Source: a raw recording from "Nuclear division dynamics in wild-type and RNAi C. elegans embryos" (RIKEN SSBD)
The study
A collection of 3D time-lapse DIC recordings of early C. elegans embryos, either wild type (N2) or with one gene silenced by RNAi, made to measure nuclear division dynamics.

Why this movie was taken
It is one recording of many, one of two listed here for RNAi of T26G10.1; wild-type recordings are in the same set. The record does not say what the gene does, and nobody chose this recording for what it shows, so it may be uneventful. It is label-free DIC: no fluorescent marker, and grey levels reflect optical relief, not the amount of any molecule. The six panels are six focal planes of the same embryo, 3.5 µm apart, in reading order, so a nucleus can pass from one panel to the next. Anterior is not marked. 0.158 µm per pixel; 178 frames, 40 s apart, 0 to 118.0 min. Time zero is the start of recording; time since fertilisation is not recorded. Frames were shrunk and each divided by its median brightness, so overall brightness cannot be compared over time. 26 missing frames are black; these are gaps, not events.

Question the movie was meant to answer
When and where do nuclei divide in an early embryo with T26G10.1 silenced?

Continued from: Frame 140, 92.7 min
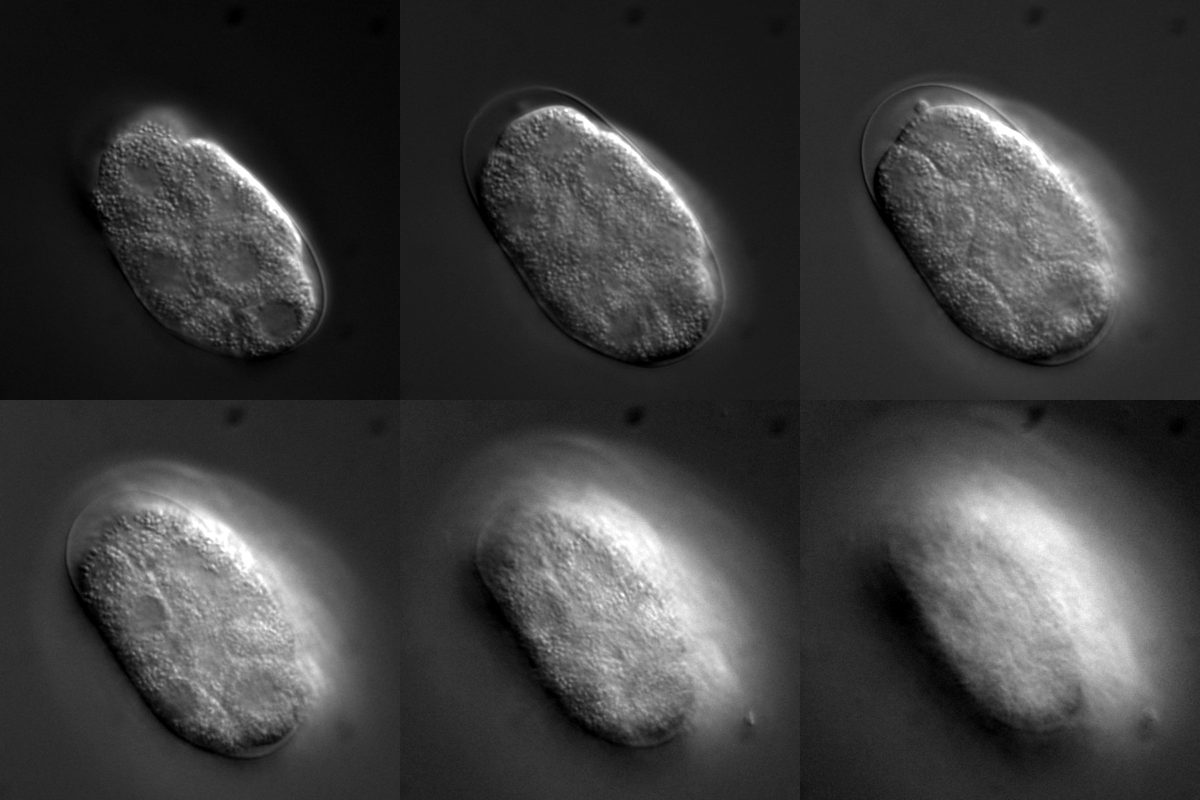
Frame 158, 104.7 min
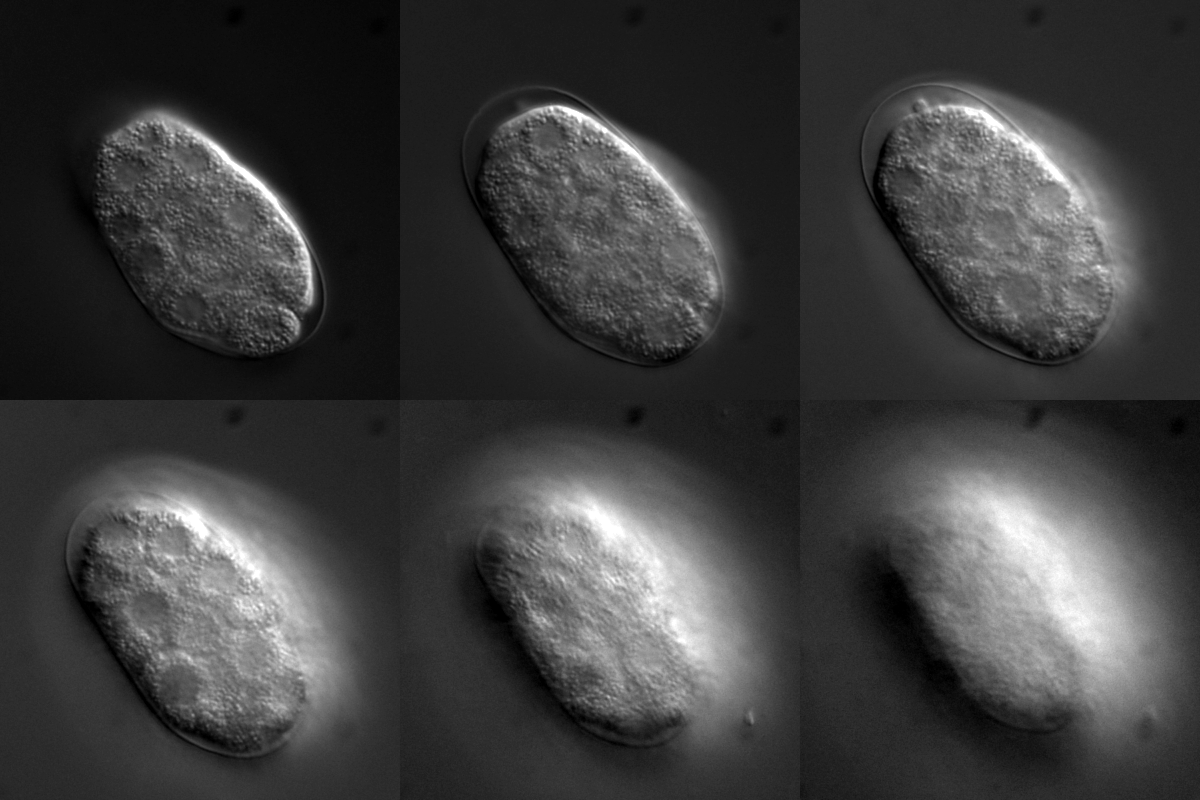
The AB lineage completes another round, probably going from eight cells to sixteen, while a posterior cell enters mitosis last. Notches and bulges along the dorsal flank at 94.0–94.7 min fit cytokinesis. By 96.7 min the surface is smooth again and small nuclei are reappearing, so the AB cycle took about 21 min, slightly longer than the last. By 104.7 min many granule-free nuclei are distinct through several planes, consistent with envelope reassembly and regrowth, and the embryo probably has 20 or more cells, though I cannot count them.

The shallow posterior nucleus moves one plane deeper between 94.0 and 95.3 min, appearing in both planes on the way, and stays large and crisp through 102.0 min. It blurs at 102.7 min and is gone from that plane by 103.3 min, suggesting envelope breakdown. A sharp cleft beside a small rounded lobe at that pole could be a furrow or mitotic rounding. With P2's division around 66–70 min, P3 is the best candidate, since germline cells cycle slowest in wild type, and the probable C nucleus had already blurred before 93 min. No RNAi defect is evident.

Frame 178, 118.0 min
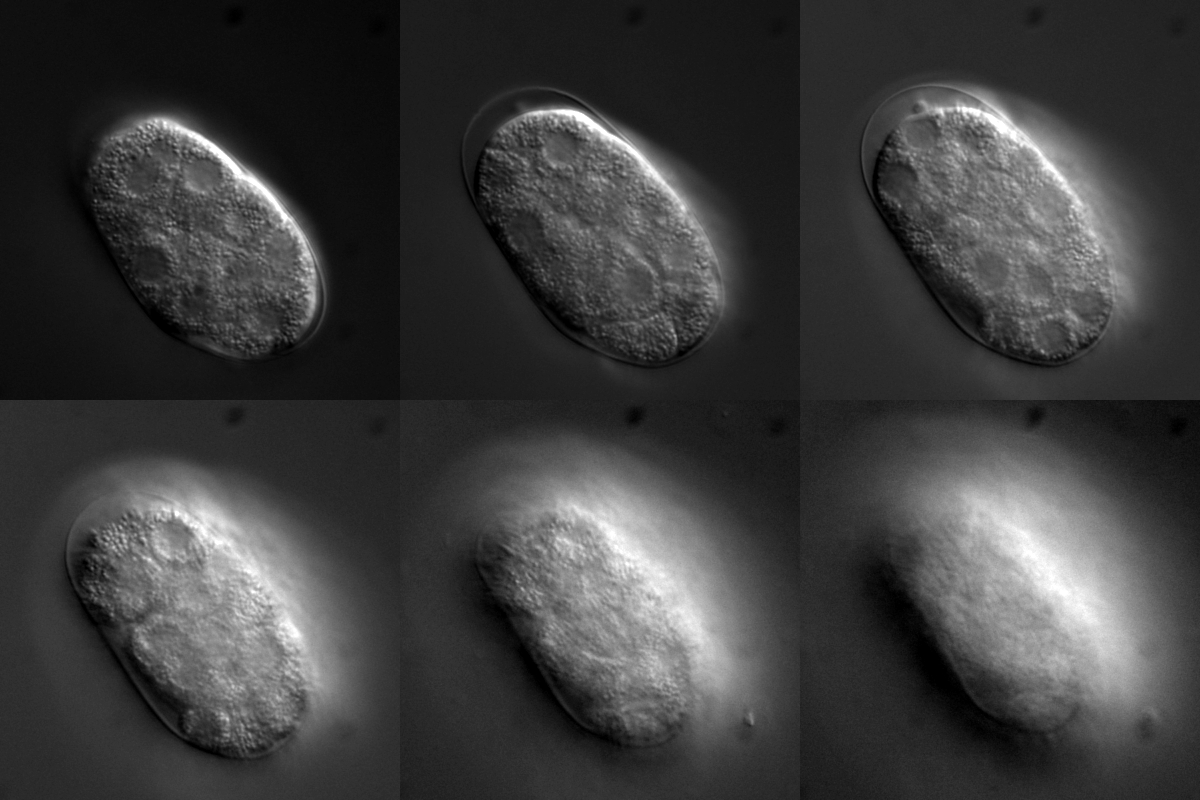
Most surface AB cells remain in interphase as the recording ends, while cells at the posterior pole and deeper inside divide on other schedules. The small posterior lobe becomes a discrete rounded cell by 106.7 min. By 111.3 min compact profiles lie at this pole in shallow and deeper planes, and the cleft soon smooths over. That favours a completed division, probably P3 into P4 and D, although both identities are inferred.

In the middle planes, large nuclei present at 111–113 min disappear by 116.0 min, leaving a broad granule-poor area in the fourth plane, probably from mitosis; MS descendants are possible. A posterior nucleus, crisp from 111.3 to 118.0 min, belongs to a slower cell, perhaps an E daughter.

Anterior AB nuclei are still sharply bounded about 23 min after the last furrows, so this cycle exceeds the previous 21 min, as maternal stores and transcription increasingly shape timing. I see no convincing gastrulation or RNAi defect; subtle delays need wild-type comparison.

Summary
The zygote uses sperm-derived polarity to build unequal daughters whose descendants divide on separate clocks. Its pronuclei meet by about 7 min, then centre and turn by 13.3 min. The pseudocleavage furrow relaxes, and a slightly posterior furrow starts at 20.7–21.3 min, making a larger AB and a smaller P1. AB rebuilds one nucleus; P1 shows two nucleus-like bodies that come together before it divides. AB furrows at 37.3 min and P1 at about 42 min, giving the four-cell rhomboid by 43–48 min, with one nucleus per cell. ABa furrows near 54 min as the embryo rolls. EMS divides by 62.7 min and P2 probably between 66 and 70 min.

AB-lineage rounds follow near 73 and 94 min, with MS and then E probably dividing near 85–88 min and P3 probably around 103–111 min. The embryo ends with probably more than 20 cells, most of its surface AB nuclei in interphase. PAR polarity, cell-cycle regulators and cortical actomyosin probably produce this order, but none of them is visible here.

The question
Partly. Through the four-cell stage the movie answers well. The zygote divides along the long axis, slightly posterior of centre. AB divides transversely, then its daughters skew (36.7–40.0 min). P1 follows 4–4.7 min later along its length. ABa divides largely left-right near 54–57 min, and EMS lengthwise at 60.0–62.7 min. Later times are lineage averages: ABp, P2, MS, E and P3 events are partly inferred, because planes 3.5 µm apart, blurred deep planes and missing frames hide nuclei.

I saw no failed division or reversed order. Two wild-type recordings from the set run faster, with about 13 min from the zygote's furrow to AB's (16 here), and their P1 lags AB by about 2–3 min. In the second T26G10.1 recording P1 shows no second nucleus and follows AB by about 2.7 min, so neither oddity of this embryo is a consistent RNAi effect. That recording's four cells appear to lie nearly in a row before they pack together, which did not happen here. With temperature and knockdown unrecorded, no gene function can be concluded.

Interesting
1. AB cycles lengthen: furrow intervals run about 16, 17, 19 and 21 min, then exceed 23 min. Wild-type cycles also slow as cells shrink (PMC4309120), probably through rising nuclear-to-cytoplasmic ratio and diluted maternal regulators. I am fairly sure of the trend, not of any RNAi contribution. Histone-GFP lineage tracing in temperature-matched controls, with knockdown measured and nucleoli labelled, would test whether impaired ribosome production adds delay.

2. P1 holds two rimmed, granule-free bodies from about 25 to 35 min, and a small third body lay beside the pronuclei from about 7 to 12 min. They may be an extra pronucleus and its descendant, or chromosomes enclosed separately after mitosis; failed merging of the parental genomes gives such cells when lamina disassembly is blocked (PMC7544505). The earlier body could equally be an aster. I am fairly sure of two bodies in P1, unsure of their origin or link to P1's longer lag. Labelling histone, lamin and centrosomes would tell these apart.

3. The embryo rolls between 52.7 and 53.3 min, as AB daughters divide. Lengthening spindles under compression, a constricting ring (PMC11194556) or chiral cortical flow (PMC7394549) could drive it. The roll is likely; its cause is a guess. Varying compression while tracking tubulin and myosin would test it.

